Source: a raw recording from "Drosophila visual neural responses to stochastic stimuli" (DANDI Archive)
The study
The authors image neurons of the motion-detection circuit in the optic lobe of living fruit flies during visual stimulation, and alter ion channel expression in single cell types to ask how the timing of excitatory and inhibitory inputs relates to the speed tuning of motion detection. Mi1 is a medulla neuron that excites T4, the direction-selective cell for light edges.

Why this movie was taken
It is one of many recordings made to measure the responses of individual cell types. This is a female control fly with no manipulation listed; other flies in the set overexpress the potassium channel slowpoke in Mi1. One panel shows two-photon fluorescence (930 nm excitation) of GCaMP6f in Mi1, brighter when calcium rises. The excerpt runs 0 to 59.69 s in 195 frames, each the average of 4 raw frames (about 0.31 s per frame, using the stated 13 Hz; the file's series header says 3 Hz, taken to be an error), so faster changes are blurred. Stored frames appear already motion-corrected, which can leave black margins and jumps. Smoothing is 1 px, contrast fixed, enlargement 2x; bleaching is not corrected. Scale and orientation are not recorded. Stimulus content and times during the clip are not stored; horizontal stripes or uniform flicker are probably stray stimulus light. The clip was not chosen for its content and may be uneventful.

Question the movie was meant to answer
Does Mi1 calcium fluorescence change over time during the visual-stimulus session, and if so where and how fast?

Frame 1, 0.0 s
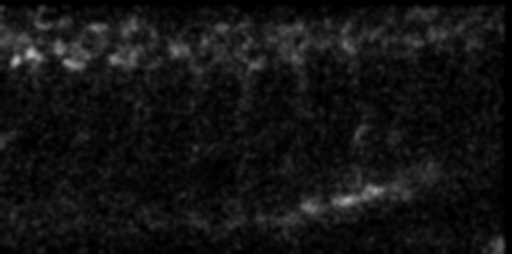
Mi1 is a columnar neuron, with one cell in each of the medulla's repeated columns, each looking at one point in visual space. From other work, its thin neurite runs through the medulla with arbors in layers M1, M5 and M9/M10. The lamina neuron L1 inhibits it (activating L1 lowers Mi1 calcium, PMC6079023); light reduces that inhibition, so Mi1 depolarizes to brightening and releases acetylcholine onto T4 dendrites in M10. The glutamate-gated chloride channel GluClα is needed for these ON responses across the brain, but not in any one cell type alone, and GABA receptors contribute (PMC6845231). T4 compares this excitation with differently timed inputs to extract direction, so Mi1's time course helps set speed tuning. GCaMP6f reports the calcium that follows depolarization, more slowly than voltage itself. This control fly should show Mi1 with its normal complement of channels, against which slowpoke overexpression can be judged.

The population is cut roughly along its columns here: two arbor bands are separated by dim neuropil, crossed by faint neurites descending from one band, with weak patches midway that may be M5 arbors. The bands are probably M1 and M9/M10, but which is which cannot be settled without orientation. GCaMP6f is brightest in clustered terminals at one end of the thicker band and along a short stretch of the other. That unevenness could reflect activity, expression or focal plane; a single frame gives no baseline, so the cells cannot yet be called active or resting.

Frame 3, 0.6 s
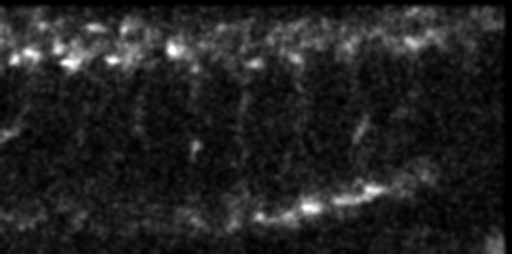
Mi1 cells in many columns are probably depolarizing together: GCaMP6f brightens progressively over 0.6 s in both arbor bands, by nearly 80% in each, while the neuropil between them stays much darker. The thinner band rises clearly by 0.3 s and its bright stretch then extends to neighbouring columns. Many terminals in the thicker band gain most between 0.3 and 0.6 s, including dim ones toward its far end. Neurites and a midway patch, perhaps an M5 arbor, also become clearer, as expected if depolarization spreads through the whole cell and opens voltage-gated calcium channels in each arbor. Frames of 0.3 s cannot establish that one layer leads.

Brightening of the visual scene, relieving L1's inhibition, would explain this, but stimulus timing is unknown. The excerpt begins some 5 minutes into the recording, so the scanning laser switching on is not a likely cause. Some spots sharpen and one short neurite segment appears only briefly, so a small focal shift may contribute. A later fall toward the starting level would favour a calcium transient.

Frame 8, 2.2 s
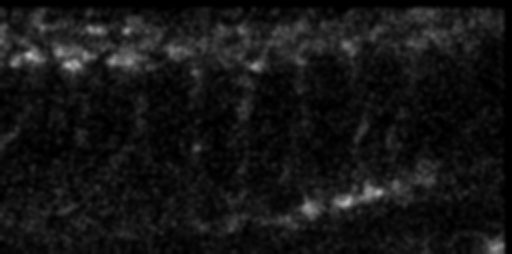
Calcium in the Mi1 population is falling back, which supports the earlier reading of a transient, as pumps and exchangers clear calcium once depolarization eases. GCaMP6f dims in both arbor bands over 1.6 s. The thinner band loses much of its brightness, and its bright stretch shortens, by 1.2 s, then changes little; the far end of the thicker band also dims early.

The terminals do not fall in step. One peaks at 0.9-1.2 s while a neighbouring terminal has already dropped sharply, and another mid-band terminal holds until about 1.8 s. Because each Mi1 views a different point, staggered luminance changes could produce this. The overall decline is slower than GCaMP6f's usual decay of a few hundred milliseconds, so calcium entry probably tapers rather than stopping at once.

A bright structure beyond the thinner band brightens by 0.9 s and stays bright, arguing against purely uniform bleaching. Several terminals blur at 2.2 s, however, so movement in depth may exaggerate the last drop.

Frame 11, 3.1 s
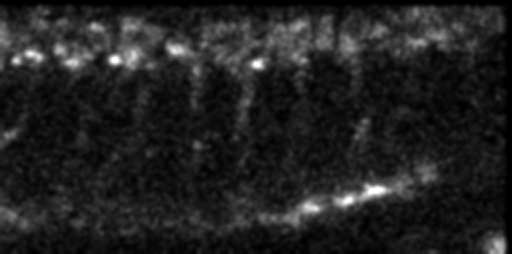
Mi1 cells in many columns are probably entering a second calcium rise, less than a second after the first decayed. GCaMP6f climbs from its low at 2.2 s through 2.5 and 2.8 s, then gains most in both arbor bands by 3.1 s, so calcium entry builds over about 0.9 s. The thinner band's bright stretch becomes nearly continuous, and neurites below the thicker band stand out again, consistent with depolarization opening calcium channels throughout each cell. A few terminals in the thicker band brighten earlier, by 2.5 s, so columns again differ in timing, perhaps because they view different points.

A repeat within about 2.5 s favours recurring brightening of the scene, relayed as renewed release from L1 inhibition, though spontaneous or network-driven activity remains possible. Recovery also rules out bleaching as the main cause of the earlier fall. Spots sharpen as they brighten, so returning focus may exaggerate the rise; a focal shift affecting both layers cannot be excluded.

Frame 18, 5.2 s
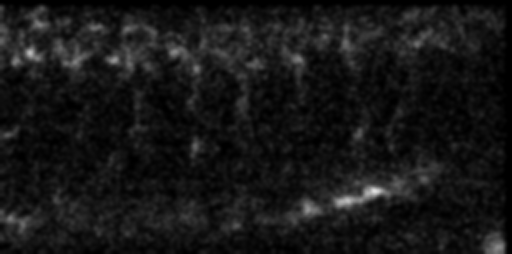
The second calcium rise peaks again at 3.7 s and then subsides, so Mi1 cells probably receive excitation for about a second before calcium entry tapers and clearance prevails. GCaMP6f dips in both arbor bands at 3.4 s and recovers by 3.7 s. The thicker band then declines steadily to a low level at 5.2 s, while the thinner band's row loses most of its gain within one frame, by 4.0 s, and changes little until 4.9 s. The dip could be a brief interruption of excitation, but the tissue shifts slightly in the same frame, so movement is at least as likely.

One column departs from the decline. A terminal midway along the thicker band roughly doubles at 4.3-4.6 s together with its own neurite and the midway patch below it, perhaps its M5 arbor, while neighbouring terminals fade. Matching changes along one cell, against the trend of the population, favour a calcium rise private to that column, probably because it views a different point, though a plane shift that brings one neurite into view cannot be excluded. The bright structure beyond the thinner band dims by 5.2 s too.

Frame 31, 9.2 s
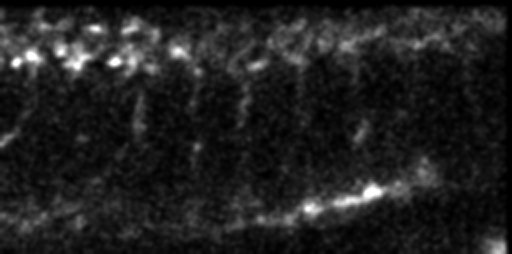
The Mi1 population stays mostly at low calcium for about 3 s, then many columns rise together. From 5.8 to 8.9 s GCaMP6f stays weak in the thicker band, but brief rises appear, at 6.2 s mainly in the thinner band and at 7.7 s in some clustered terminals. At 9.2 s it jumps within one 0.3 s frame, doubling in several clustered terminals, with clear gains in the thinner band's bright stretch and toward the thicker band's far end. Some mid-band terminals gain little. The same terminals were already recognisable at 8.6 s and mainly become brighter, and the structure beyond the thinner band hardly changes, so calcium entry explains the jump better than a uniform gain in signal. The tissue also shifts slightly in that frame, so refocusing may add to it.

Activation this broad and fast probably reflects many columns losing L1 inhibition at once as the scene brightens, although shared network drive is possible. This rise comes about 6 s after the previous one, against 2.5 s before, so the drive is not strictly periodic; irregular luminance changes would fit. One neurite segment appears from 8.0 s, before the main rise, which could be early local calcium or a change in plane.

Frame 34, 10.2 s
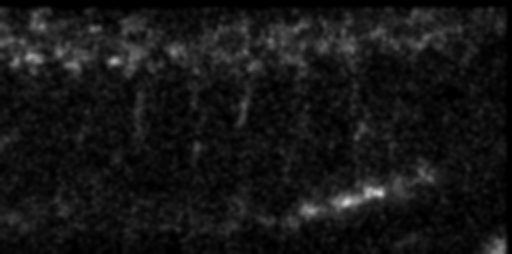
Calcium in the Mi1 population peaks only briefly and then clears, so this activation was probably shorter than the earlier two, which stayed high for about a second. GCaMP6f drops most steeply in the first 0.3 s in both arbor bands, then declines more slowly to 10.2 s. That fast first phase fits GCaMP6f's usual decay of a few hundred milliseconds, as if calcium entry stopped abruptly and pumps and exchangers took over. Renewed L1 inhibition as the scene darkened could end the drive this way, though the stimulus is unknown.

Columns differ again: one cluster in the thicker band loses most of its signal by 9.5 s, while terminals on either side of it fade more gradually. The thinner band's bright stretch dims but remains the strongest signal, so its arbors may retain more calcium, or simply hold more indicator. Some terminals change shape at 9.5 s, so slight movement in depth may exaggerate the first drop.

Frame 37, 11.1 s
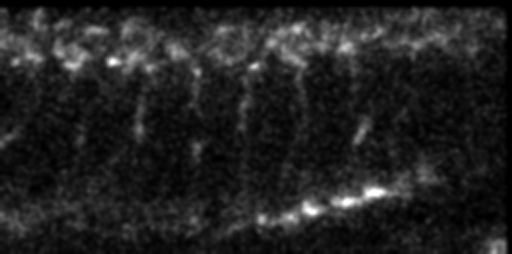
Most Mi1 columns in view enter a fourth calcium rise, about 2 s after the last peak. GCaMP6f stays low in both arbor bands until 10.8 s, with the thinner band still dimming, then jumps within one 0.3 s frame. This abrupt onset probably reflects renewed depolarization as L1 inhibition is relieved together across columns, opening calcium channels before clearance is complete.

The signal rises along much of each cell: terminals in the thicker band, several descending neurites and the thinner band's bright stretch all gain at 11.1 s. That stretch resolves into a row of separate spots, probably arbors of neighbouring columns. One midway patch, perhaps an M5 arbor, becomes clearer from 10.5 s, before the population; early local calcium or a change in plane could explain it.

Arbors also sharpen at 11.1 s, so refocusing may add to the jump, but the bright structure beyond the thinner band does not brighten comparably, arguing against a uniform gain in signal.

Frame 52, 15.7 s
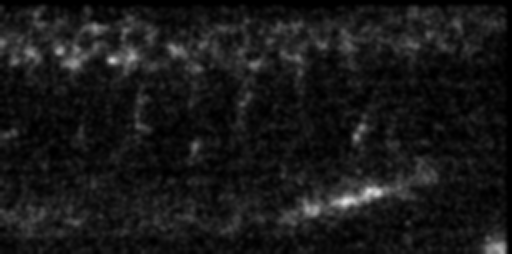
Mi1 calcium rises and falls repeatedly for about 4 s, then nears its low level in the thicker band by 15.7 s. GCaMP6f has already fallen by 11.7 s, is higher than before at 12.6 s, intermediate at 13.5 s and recovered at 13.8-14.2 s, so the fourth rise was brief and at least two more followed. Depolarization probably recurs faster than calcium can fully clear, as expected if scene brightness fluctuates irregularly and L1 inhibition follows it.

A further, partial rise separates the columns at 14.8-15.1 s. One terminal midway along the thicker band and its descending neurite remain bright at 14.8 s, while the arbor and neurite of a nearby column have already faded; at 15.1 s terminals closer to the clustered end are brightest, and the first has dimmed. The thinner band's bright stretch also recovers at 14.8 s and still holds intermediate signal at 15.7 s, when most thicker-band terminals are dim, so the layers do not reach low calcium together. This strengthens the case for column-specific input, probably from different viewing points, because a uniform change in focus or laser power would not spare one of two close cells. Local tilt of the tissue remains possible.

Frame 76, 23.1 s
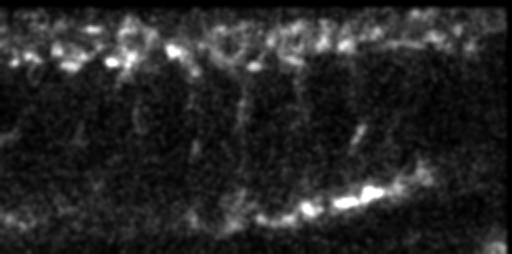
Mi1 cells stay at low calcium for several seconds, make a brief rise confined mainly to some columns, and then activate together across most columns. GCaMP6f is low in both arbor bands from about 16.9 to 18.8 s, increases from 19.1 s, peaks at 19.7 s and is mostly lost by 20.3 s. At that peak several clustered terminals are about as bright as at any time so far, and one end of the thinner band's row brightens too, while terminals midway along the thicker band hardly change. From 21.8 s one of those mid-band terminals, the far end of the thicker band and part of the row rise instead. By 23.1 s nearly the whole thicker band and row have brightened, reaching a higher population level than before.

The same cells can therefore respond strongly or not at all in successive rises. Drive to each column probably differs from moment to moment, as expected if separate points of the scene brighten and relieve L1 inhibition at different times, though the stimulus is unknown. Arbors gain more than most neurites at 23.1 s, perhaps because calcium channels or indicator are concentrated there. Sharper terminals suggest some refocusing. The structure beyond the thinner band brightens too, so it cannot serve as an unchanging reference, but the unequal gains between columns argue against a uniform change in signal.

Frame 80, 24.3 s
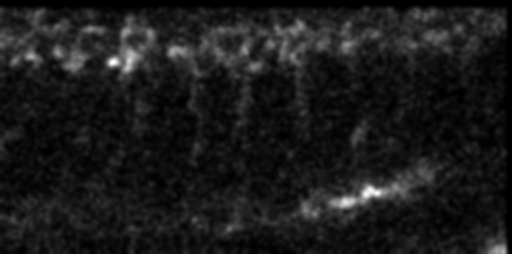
The Mi1 population is clearing calcium from its latest joint activation, and the gradual decline suggests that calcium entry tapers as depolarization eases. GCaMP6f in the thicker band stays near its peak until 23.7 s and then falls to an intermediate level by 24.3 s, more slowly than after the 9.2 s peak, so L1 inhibition probably returns less abruptly here, though the stimulus is unknown.

Columns leave the active state at different times. In the thinner band, weaker arbors at the edge of the bright row fade within 0.3-0.6 s, while the adjacent arbor holds until 24.0 s and dims sharply by 24.3 s. The strongest arbors outlast both, although clipped brightness may hide their early decline. In the thicker band, one terminal fades steadily from 23.4 s, whereas a nearby one stays bright until 23.7 s and then drops.

Several descending neurites remain visible as the arbors dim, perhaps because a slight change in plane brings more of them into view. The structure beyond the thinner band keeps brightening until 23.7 s, after the arbors peak, and then dims with them. This lag suggests slower calcium in another compartment or cell rather than a uniform loss of signal.

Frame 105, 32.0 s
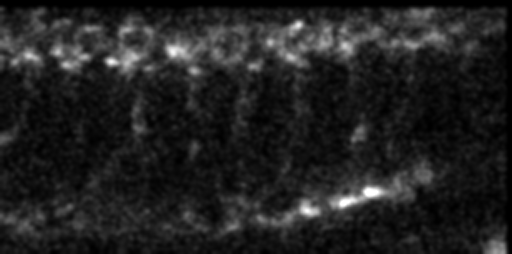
Mi1 cells stay near low calcium for about 3 s and then activate twice, recruiting different columns each time. After brief partial rises at 24.9 s, mainly in the thinner band, and 26.2 s, GCaMP6f reaches a low in both bands at 26.8 s. It remains weak in the thicker band through 29.5 s, while one end of the thinner band's row brightens alone at 28.6 s. At 29.8 s both bands jump within one 0.3 s frame, most in the clustered terminals. The signal stays raised until 30.5 s, eases by 31.1-31.4 s and rises again by 32.0 s. The second rise favours mid-band terminals, the thicker band's far end and dimmer arbors alongside the row, while the clustered terminals do not exceed their first response. Two pulses of scene brightening at different points would explain this, each relieving L1 inhibition in its own columns, though the stimulus is unknown.

Single columns also differ. At 25.5 s one terminal and its neurite remain bright as neighbours fade; at 32.0 s that terminal gains only modestly while adjacent ones brighten more. Some sharpening accompanies the rises, so refocusing may contribute. The structure beyond the thinner band changes little at 29.8 s and is brighter at 32.0 s.

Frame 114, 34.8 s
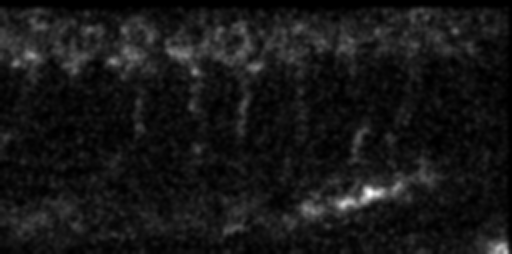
The Mi1 population holds raised calcium for about a second, then clears it in stages, with one brief recovery on the way. GCaMP6f in both arbor bands dips at 32.3 s, peaks at 32.6-32.9 s, falls by 33.2-33.5 s, rises partly again at 33.8 s, and drops within one frame to a low level in most terminals at 34.8 s. Drive probably weakens, returns briefly and then ends as L1 inhibition is restored, though the stimulus is unknown.

The thinner band's row shows staggered timing: the arbor at one end gains most at 32.6-32.9 s and fades by 34.8 s, while its neighbours retain more signal. One midway patch, perhaps an M5 arbor, peaks at 32.6 s and stays above its low level through 33.8 s before dimming. One mid-band terminal and its neurite are bright again at 33.8-34.5 s as the clustered terminals fade.

Several neurites remain clear at 34.8 s although the terminals above them fade and blur. Thin processes usually clear calcium quickly, so this probably reflects resting indicator fluorescence or a shifted plane, and movement in depth may exaggerate the final drop. The structure beyond the thinner band brightens after the arbors, peaks at 33.8 s and dims only partly by 34.8 s, so its signal changes more slowly than theirs.

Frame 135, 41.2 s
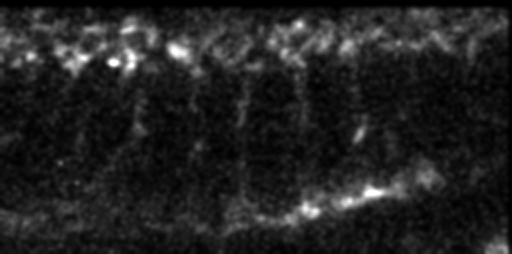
Mi1 cells stay mostly near low calcium for about 5 s, the longest lull so far, then activate together across most columns within 1.2 s. The lull does not begin in every arbor at once: at 35.1 s the thinner band's row jumps back, its end arbor most of all, and one thicker-band terminal recovers, before all fade by 35.7 s. A small rise in a few clustered terminals follows at 37.2 s. At 40.0 s both bands, the neurites and the neuropil dim in one frame, so a slight change in plane may deepen that low. GCaMP6f then climbs in two steps, at 40.6 and 41.2 s, when the thicker band has brightened along its length and the thinner band's row extends into neighbouring arbors. Scene brightening probably relieved L1 inhibition across many columns. The strong rise shows that the cells and indicator remain responsive.

Columns still differ: one mid-band terminal gains little between strongly brightening neighbours, perhaps because of its viewing point. At 38.2 s the thinner band and a midway patch partly recover while the thicker band's clustered terminals stay dim and blurred; tilt could explain this better than layer-specific calcium. The structure beyond the thinner band also brightens by 41.2 s, but proportionally less than either band, so the rise is not simply a uniform signal gain.

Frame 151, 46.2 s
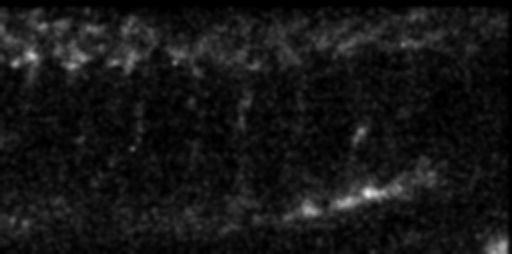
The Mi1 population clears one calcium rise and activates twice more before returning to low calcium, probably as L1 inhibition is relieved and restored with scene brightness. GCaMP6f falls in both arbor bands to a low at 41.8 s, recovers from 42.2 s to a second peak at 43.1 s, and falls again by 43.7 s. At 44.6 s both bands, several neurites and midway patches brighten together, including weak arbors at the thinner band's far end, to the highest population level so far; the signal is lower by 45.2 s and low in most terminals by 46.2 s.

The mid-band terminal that gained little at 41.2 s brightens strongly along with its neurite at 43.1 s and again at 44.6 s, so its column can respond and its drive probably differed earlier. In the thinner band's row, the end arbor fades ahead of its neighbours after the first rise but stays bright at 45.2 s, which favours changing input over a fixed difference in indicator.

The structure beyond the row brightens with the second rise, peaks at 43.4 s and is still bright as the arbors dim at 43.7 s. It rises again at 44.6 s and then decays over more than a second, more slowly than the thicker band. It therefore follows the same events with slower kinetics, as a cell body or another compartment with slower calcium clearance might.

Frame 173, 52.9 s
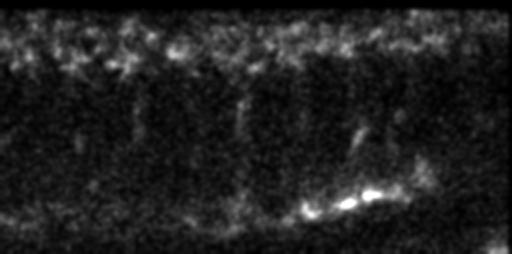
Mi1 cells go through modest calcium rises, clear most of the signal, then begin another. A brief rise at 46.8 s is strongest in a few clustered terminals, one of which still holds signal at 47.4 s. GCaMP6f then increases in both arbor bands from 48.3 s, eases by 49.5 s, recovers by 50.8 s and is low in most terminals at 51.7 s. At 52.9 s the thinner band's row is brightest, and the thicker band gains along its middle and far end. L1 inhibition is probably relieved and restored repeatedly as scene brightness varies.

The clustered terminals favour the first rises and recover only partly at 52.9 s, when a terminal just beyond them brightens strongly. Changing drive to each column would explain this, but the tissue is displaced from 52.0 to 52.9 s and its arbors look least like their usual pattern then, so the different spread at 52.9 s may come largely from a different plane of section. The earlier differences, such as one cluster staying bright at 47.4 s while its neighbour is dim, are not tied to that displacement.

Some neurites stay visible at 51.7 s while terminals are dim, so they probably show resting indicator in the focal plane.

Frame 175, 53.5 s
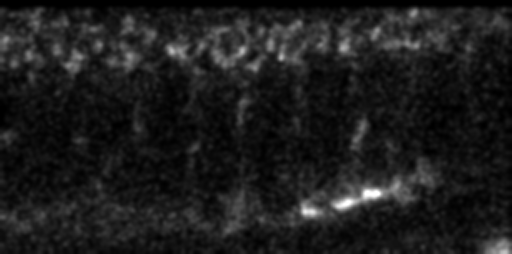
Mi1 cells do not visibly build further on the activation seen at 52.9 s. GCaMP6f is somewhat lower by 53.2 s in both arbor bands, most clearly in the clustered terminals and the weaker arbors beside the thinner band's bright row, and changes little to 53.5 s, while the most strongly labelled arbors stay bright. Calcium entry may have eased in many columns, as if L1 inhibition returned soon after, though the stimulus is unknown.

The tissue moves back toward its usual position between 52.9 and 53.5 s, however, so part of this softening is probably a change of plane rather than loss of calcium. The arbors change shape in keeping with that: at 53.5 s the thicker band's terminals sharpen and one mid-band arbor resolves into a ring, without a general brightening. The ring probably shows processes of one or more Mi1 cells around unlabelled neurites. Whether this third rise ended or merely looks weaker in a different plane cannot be decided from these frames.

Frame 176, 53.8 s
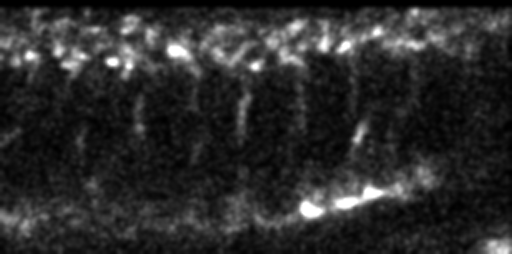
Mi1 cells in most columns show a renewed calcium rise within one 0.3 s frame, probably because brightening relieves L1 inhibition across many columns at once. GCaMP6f jumps along the thicker band by about 70%, the highest population level in the clip so far, and roughly doubles in several compact terminals at its inner edge, while several descending neurites also gain. The thinner band's row and the weaker arbors on both sides of it brighten too, though clipped brightness hides how much the strongest gain. The rise thus reaches both layers and the processes between them, as expected from depolarization of whole cells.

Part of the jump is probably a return of focus: the mid-band ring breaks into separate streaks and nearby terminals change shape. The structure beyond the thinner band brightens by nearly half as well, so it does not exclude a gain in overall signal. The unequal gains, from about a fifth in one midway patch to more than double in some compact terminals, still favour calcium entry. The softening at 53.2-53.5 s may therefore have been movement in depth within a continuing activation.

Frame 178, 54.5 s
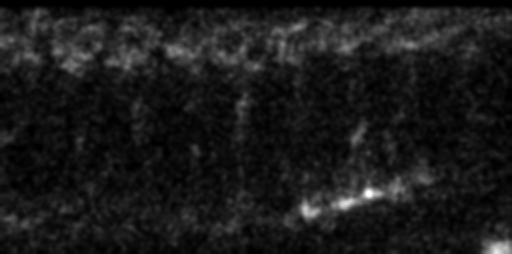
The Mi1 population clears its calcium quickly, which probably means entry stopped almost at once in most columns, as if darkening restored L1 inhibition. GCaMP6f falls in both arbor bands by 54.2 s and again by 54.5 s, fast enough to fit the indicator's usual decay of a few hundred milliseconds. The compact terminals at the thicker band's inner edge lose most, while the thinner band's row dims but still outshines its neighbours, perhaps because it holds more indicator.

The loss is staggered within cells. Terminals drop first, while several neurites and a midway patch, perhaps an M5 arbor, keep much of their signal at 54.2 s and fade by 54.5 s. Thin processes would normally clear at least as fast, so this order may reflect movement in depth rather than delayed clearance. Terminals blur at 54.5 s and ring-like arbors reappear, as at 53.5 s, so a shifted plane probably exaggerates the fall. The structure beyond the row stays bright, arguing against uniform signal loss.

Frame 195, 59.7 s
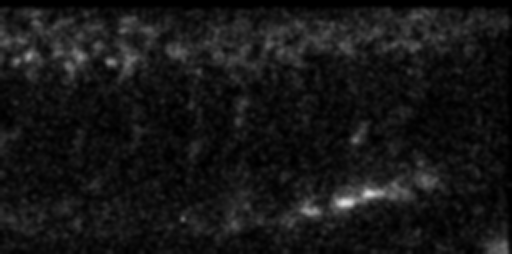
Mi1 calcium reaches a low by 55.4-55.7 s, and the population then makes two modest rises before ending the clip low in most columns. GCaMP6f increases from 56.0 s, first in the thinner band's row and the weak arbors beside it and only slightly in the thicker band. It eases by 57.2-57.8 s, jumps within one frame to a second, clearer peak at 58.2 s in both bands, is already falling by 58.5-58.8 s and is low again at 59.7 s. Weak, repeated relief from L1 inhibition would explain this, though the stimulus is unknown.

The row's end arbor loses most of its signal by 55.4 s while its neighbours stay brighter, then recovers at 56.0 s. It also changes shape repeatedly, so movement in depth probably contributes. Most neurites nearly vanish at 55.4-55.7 s, so their earlier visibility at low calcium probably depended on the focal plane. The structure beyond the row brightens slowly from 56.0 s to 56.9 s and again at 58.2 s, so it takes part in these rises, with a lag in the first.

Across the minute, both layers show recurring rises, the fastest within 0.3 s. The strongest comes late, at 53.8 s, so nothing here suggests fatigue or bleaching.

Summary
Mi1 carries signals from the outer medulla to T4. From other work, L1 inhibits Mi1 (PMC6079023) through glutamate-gated chloride channels, with GABA receptors contributing to ON responses (PMC6845231); brightening relieves the inhibition, Mi1 depolarizes, calcium enters and acetylcholine excites T4. Here, calcium in many columns rose and cleared repeatedly. GCaMP6f peaked in both arbor bands, and often in neurites between them, at 0.6, 3.1-3.7, 9.2, 11.1, 12.6, 13.8-14.2, 23.1, 29.8, 32.9, 41.2, 43.1, 44.6 and 53.8 s, highest at 44.6 and 53.8 s. Other rises favoured some columns, as in the clustered terminals at 19.7 s, or were modest (46-52 and 56-59 s). The longest lull lasted about 5 s (35.7-40.3 s). Some activations ended quickly (9.2, 53.8 s), others gradually or in stages (23.1-24.3, 32.9-34.8 s), suggesting that calcium entry stopped at once or tapered. Irregular scene brightness probably drove this, but the stimulus is unknown. Calcium ended low, near its starting level.

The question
Partly answered. Mi1 fluorescence clearly changes: compare the low frames at 0.0, 40.0 and 59.7 s with 44.6 and 53.8 s, when the thicker band is about 2.3 times brighter. The largest changes are in compact terminals at the thicker band's inner edge and in the thinner band's row, where clipping hides the full peaks. The fastest rises take one 0.31 s frame (8.9-9.2, 10.8-11.1, 29.5-29.8, 53.5-53.8 s); the thicker band falls halfway in about 0.6-1.2 s after most single peaks. Averaging and GCaMP6f itself hide faster kinetics. Small displacements (for example 52.0-52.9 s) alter some patterns, and the neuropil background brightens along with the arbors, from out-of-focus signal or stray light, but unequal gains between columns, gains that survive subtracting that background, and full recovery argue against bleaching or uniform gain. Faint horizontal stripes recur throughout and are probably stimulus light, yet their timing could not be tied to the rises. Three other control recordings show different time courses, one with a sustained rise of about 6 s. Without stimulus times, visual responses, latency and speed tuning cannot be established.

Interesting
1. Columns differ in timing. At 4.3-4.6 s one terminal brightens with its own neurite and midway patch as neighbours fade; at 19.7 s clustered terminals rise while mid-band ones do not; at 14.8 s one terminal and its neurite stay bright beside a faded column. Different viewing points could explain this. Moderate confidence, because tissue may tilt. Test: map each column's receptive field with volumetric imaging and a static red marker.

2. The thinner band's row remains the brightest of the arbor signals when terminals are low (24.3, 46.2, 59.7 s). This could mean sustained calcium in these arbors, stronger expression or a favourable plane. The observation is secure, its cause uncertain. Test: normalize GCaMP to a co-expressed red protein and identify layers with a neuropil stain.

3. The structure beyond the row follows the Mi1 arbors, but often later and more slowly: it peaks at 23.7 s after the arbors' 23.1 s, and at 43.4 s after their 43.1 s, and decays over more than a second after 44.6 s. It could be a Mi1 cell body, where calcium clears slowly, or another cell. Low to moderate confidence, as it is cut by the edge of the field. Test: image a wider field, trace it to its neurite, and compare its decay with its own arbors.

